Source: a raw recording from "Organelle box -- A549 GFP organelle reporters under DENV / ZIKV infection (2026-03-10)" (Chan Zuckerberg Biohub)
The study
Live A549 human lung adenocarcinoma cells, each well carrying one GFP-tagged organelle marker, were imaged in 3D on a spinning-disk confocal in two uninfected wells, one Dengue-virus well and one Zika-virus well. The collection allows organelles and cell form to be compared across these conditions over time.

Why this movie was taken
It is one field of uninfected control well A4, one of 31 uninfected fields with this marker (wells A4 and B4); it was not chosen for what it shows and may be uneventful. Left: GFP-tagged SLC3A2, a plasma membrane marker, as a maximum projection that may not span the whole cell depth, shown with gamma 0.7 and fixed contrast; the brightest parts can saturate. Right: label-free phase of the same field, one plane, reconstructed from brightfield. No channel reports infection. There are 4 frames, at 0, 6, 12 and 18 h after the first frame; cells can move, divide or detach unseen between them. The stated scale is 0.353 µm per pixel. No correction for bleaching, drift or focus was added. Fields of one well may overlap and are not independent replicates.

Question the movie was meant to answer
In uninfected cells, do the SLC3A2 signal and the number, shape and arrangement of the cells change over 18 h, and if so how?

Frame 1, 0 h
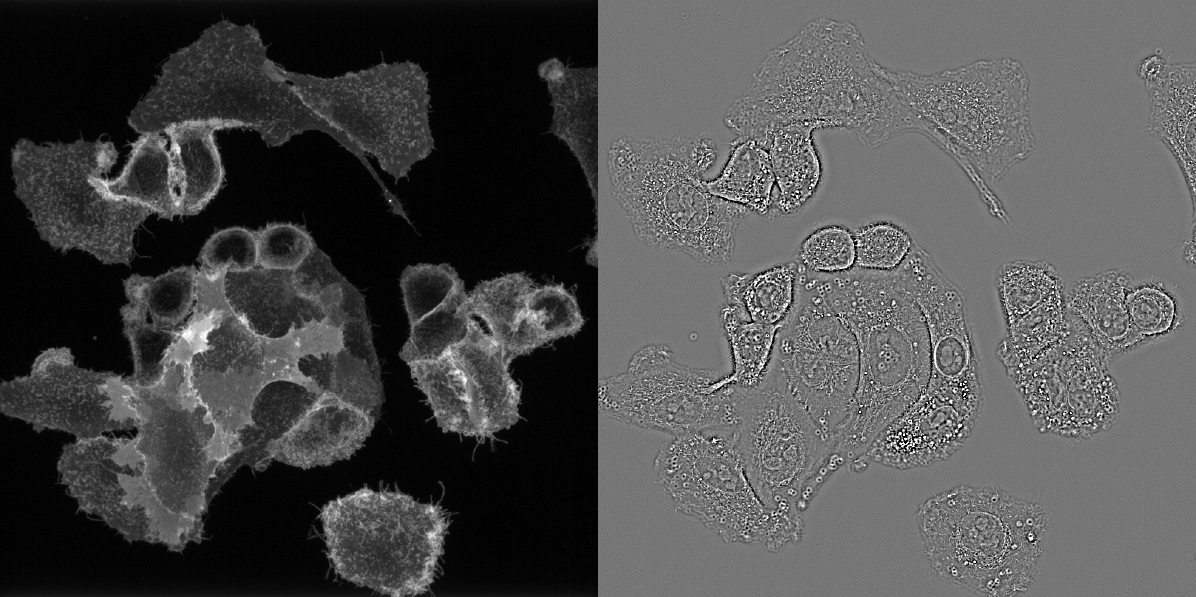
SLC3A2 (CD98 heavy chain) is a single-pass membrane glycoprotein. It carries partner light chains such as LAT1 and xCT to the cell surface for amino-acid exchange, and it also binds β-integrins, linking nutrient uptake to adhesion. Here its GFP tag outlines the membrane of A549 cells, an epithelial-derived line that spreads, crawls, divides and forms loose islands. With no virus present, the movie tests how much growth and movement alone change the marker and the cells over 18 h.

The culture is sparse, with about twenty-five cells in islands and singles and more than half of the substrate still free. SLC3A2 lies mainly at the surface: it lines cell edges and contacts, and marks short dots and streaks on the cell tops, probably microvilli or small folds. The solitary cell bristles with fine protrusions, and an upper spread cell trails a thin tail, as migrating cells do.

In the central island, jagged, evenly brighter sheets probably mark neighbours' thin lamellae lying over one another, their membranes too close in depth to resolve, rather than local enrichment of SLC3A2. Two compact, rounded cells abut at the island's upper edge, and another pair sits between spread cells above. Either could be recent daughters, but no division has been seen.

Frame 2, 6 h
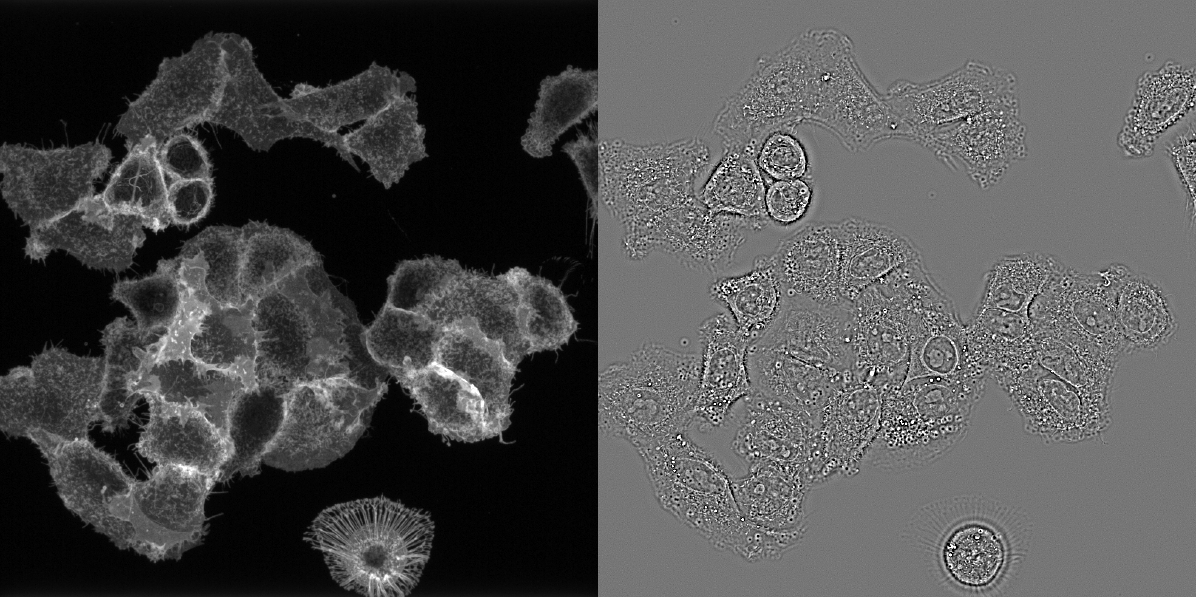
The culture is dividing briskly. Each of the three spread cells of the upper group had one nucleus; each has been replaced by two flat cells, every one with its own nucleus and a new SLC3A2-lined boundary, so all three probably divided and respread unseen. One of the two compact cells beside them has given way to two small abutting spheres, probably fresh daughters. A large cell low in the central island is likewise now two, pressed together along a bright contact.

The solitary cell is probably in mitosis. It has pulled in its spread body and rounded up, leaving a radial skirt of SLC3A2-lined retraction fibres where it had been attached. In other cells, such fibres help position the spindle and guide respreading (PMC7614879). The smooth, unblebbed sphere argues against apoptosis, though no chromosomes are resolved. Its body looks small in SLC3A2, probably because the projection captures mainly its base.

The compact pair atop the central island has flattened and broadened, as daughters do after division, supporting the earlier guess. The tail in the upper group is gone, probably retracted as its cell divided; a faint SLC3A2 thread where its tip lay may be membrane left behind. The central island just touches the right-hand cluster. Lamellar overlaps have changed shape as cells moved, while SLC3A2 remains mainly at the surface.

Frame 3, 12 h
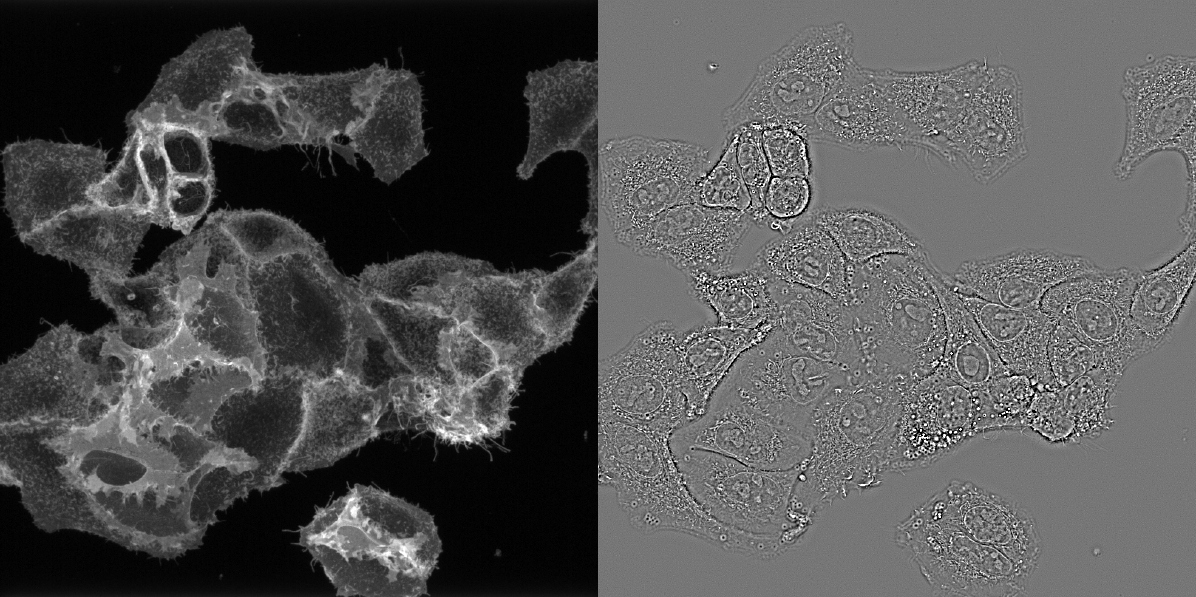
The uninfected culture keeps proliferating and is closing up into a more continuous sheet. The solitary rounded cell has been replaced by two flattened, abutting cells, each with its own nucleus, which strongly supports the mitosis reading. Its daughters have respread within 6 h, and the radial retraction fibres are gone. SLC3A2 now lines their contact and brightens where their margins probably overlap.

The paired spheres in the upper group behave differently: they are still compact, one nearly round. If they are daughters, they are respreading slowly, perhaps because they adhere poorly. A new boundary beside them suggests that their triangular neighbour also divided.

The central island and right-hand cluster are now broadly joined, and a spread daughter in the upper group already touches the island's left shoulder. Gaps on the island's left have narrowed. There, jagged lamellar sheets extend farther over or under neighbours, leaving an oval window where membranes probably do not overlap. Along the right-hand cluster's lower edge, where two cells lay, about four now crowd together. Some are compact, with dense SLC3A2-lined folds and protrusions, so division is likely there too. SLC3A2 stays mainly at the surface, so its brighter patches probably reflect membrane geometry more than increased expression.

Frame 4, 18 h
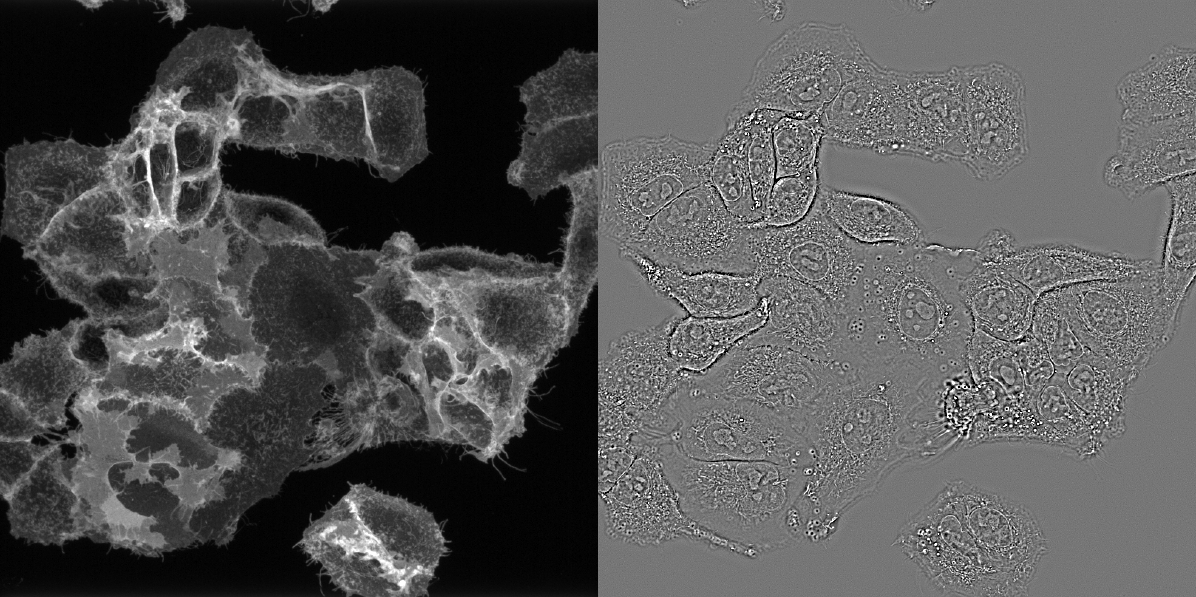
The uninfected culture ends better connected, with few new cells in this interval but continued remodelling. The upper group has merged broadly with the central island, closing the gap between them beneath a wide lamellar sheet. Its paired spheres have lost their roundness and become angular, with tall SLC3A2-lined contacts, but they have hardly spread. Crowding may now shape them. In the right-hand cluster the compact, folded cells along the lower edge have flattened into small cells with distinct nuclei, as respreading daughters would. At the island's left margin, two abutting cells lie where one spread cell had been, from division or entry across the field's edge.

The granular, vesicle-rich cell at the central island's right has shrunk from its neighbour into a compact mass, leaving a fan of SLC3A2-lined strands, probably retraction fibres. Migration, mitotic rounding or early death could explain this. The large central cells beside it lie broad and flat, with short microvillus-like marks. On the left, overlaps have shifted again and SLC3A2 brightness climbs in roughly equal steps from window to sheet to brightest sheet, as stacked membranes would produce.

Over 18 h, cells divided, respread and joined. SLC3A2 stayed mainly at the surface, redistributing with contacts, folds and overlaps. Typical brightness over cell-covered area ended only about 15% higher, too small a rise to separate expression from geometry.

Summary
A549 cells grow as an adherent epithelial population, and membrane SLC3A2, known to support amino-acid exchange and integrin signalling, traces their edges, contacts and protrusions. At 0 h about twenty-five cells formed loose islands. By 6 h the three spread cells of the upper group had each been replaced by two, a compact neighbour by two small spheres, and the compact pair atop the central island had flattened. The solitary spread cell had rounded within a skirt of retraction fibres, probably in mitosis. At 12 h two nucleated, abutting cells occupied its place, so daughters had probably formed and respread. The central island had joined the right-hand cluster and touched the upper group, while the upper pair stayed compact. At 18 h the upper group had merged broadly with the island, the compact pair had become angular, and folded cells in the right-hand cluster had flattened. A granular cell had contracted, leaving probable retraction fibres. Throughout, neighbouring lamellae probably overlapped and shifted, brightening SLC3A2 where membranes stacked. Growth and migration thus rebuilt the islands into a more continuous, still active sheet.

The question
Partly. Cell number rose from about 25 to 32, 37 and 38 by nucleus count (uncertain by a few, especially at margins), mostly in the first 12 h. The clearest probable division is the solitary cell's (0, 6 and 12 h); immigration may contribute. Cell-covered area grew from about 43 to 61% of the field. Cells rounded, respread and flattened; separate groups joined from 6 h and broadly by 12 and 18 h. SLC3A2 remained mainly at the surface in all four frames, but its pattern followed new contacts, folds and probable overlaps. Median brightness over covered area rose about 15%, nearly all by 6 h; another A4 field rose about 20% and a B4 field fell about 8%, so no consistent trend appears. Expression change cannot be settled, because geometry, projection depth, saturation and possible bleaching affect brightness. Six-hour gaps hide most events, and one field cannot represent all uninfected cells.

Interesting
1. The solitary cell's daughters reoccupied its former footprint (0–12 h), covering about 95% of it within the field after allowing for stage drift. In other cells retraction fibres preserve a memory of the mother's shape and guide respreading (PMC7614879), which may apply here. The footprint match is clear, guidance uncertain. Minute-scale imaging with a DNA dye, active-integrin label and laser cutting of fibres could test it.

2. Daughters differ in spreading: the solitary pair flattened by 12 h, whereas the upper pair stayed compact, then became angular but hardly wider at 18 h. Neighbours may confine them, or their adhesion or cortical tension may differ. The difference is clear, though the upper pair's kinship is only probable. Lineage tracking, traction measurements and replating them apart could separate these.

3. Central-island cells seem to extend lamellae over or under neighbours, especially at 0, 12 and 18 h, suggesting weak contact inhibition of locomotion. At 18 h linearised SLC3A2 brightness rose in near-equal steps (about 0.09, 0.28 and 0.47 of the display range) from window to sheet to brightest sheet, which favours stacked membranes over local enrichment. The cause is unknown. Mosaic two-marker labelling with high-resolution z-stacks could confirm overlap, and E-cadherin manipulation could test contact strength. This matters because overlap could mimic marker enrichment in infected wells.

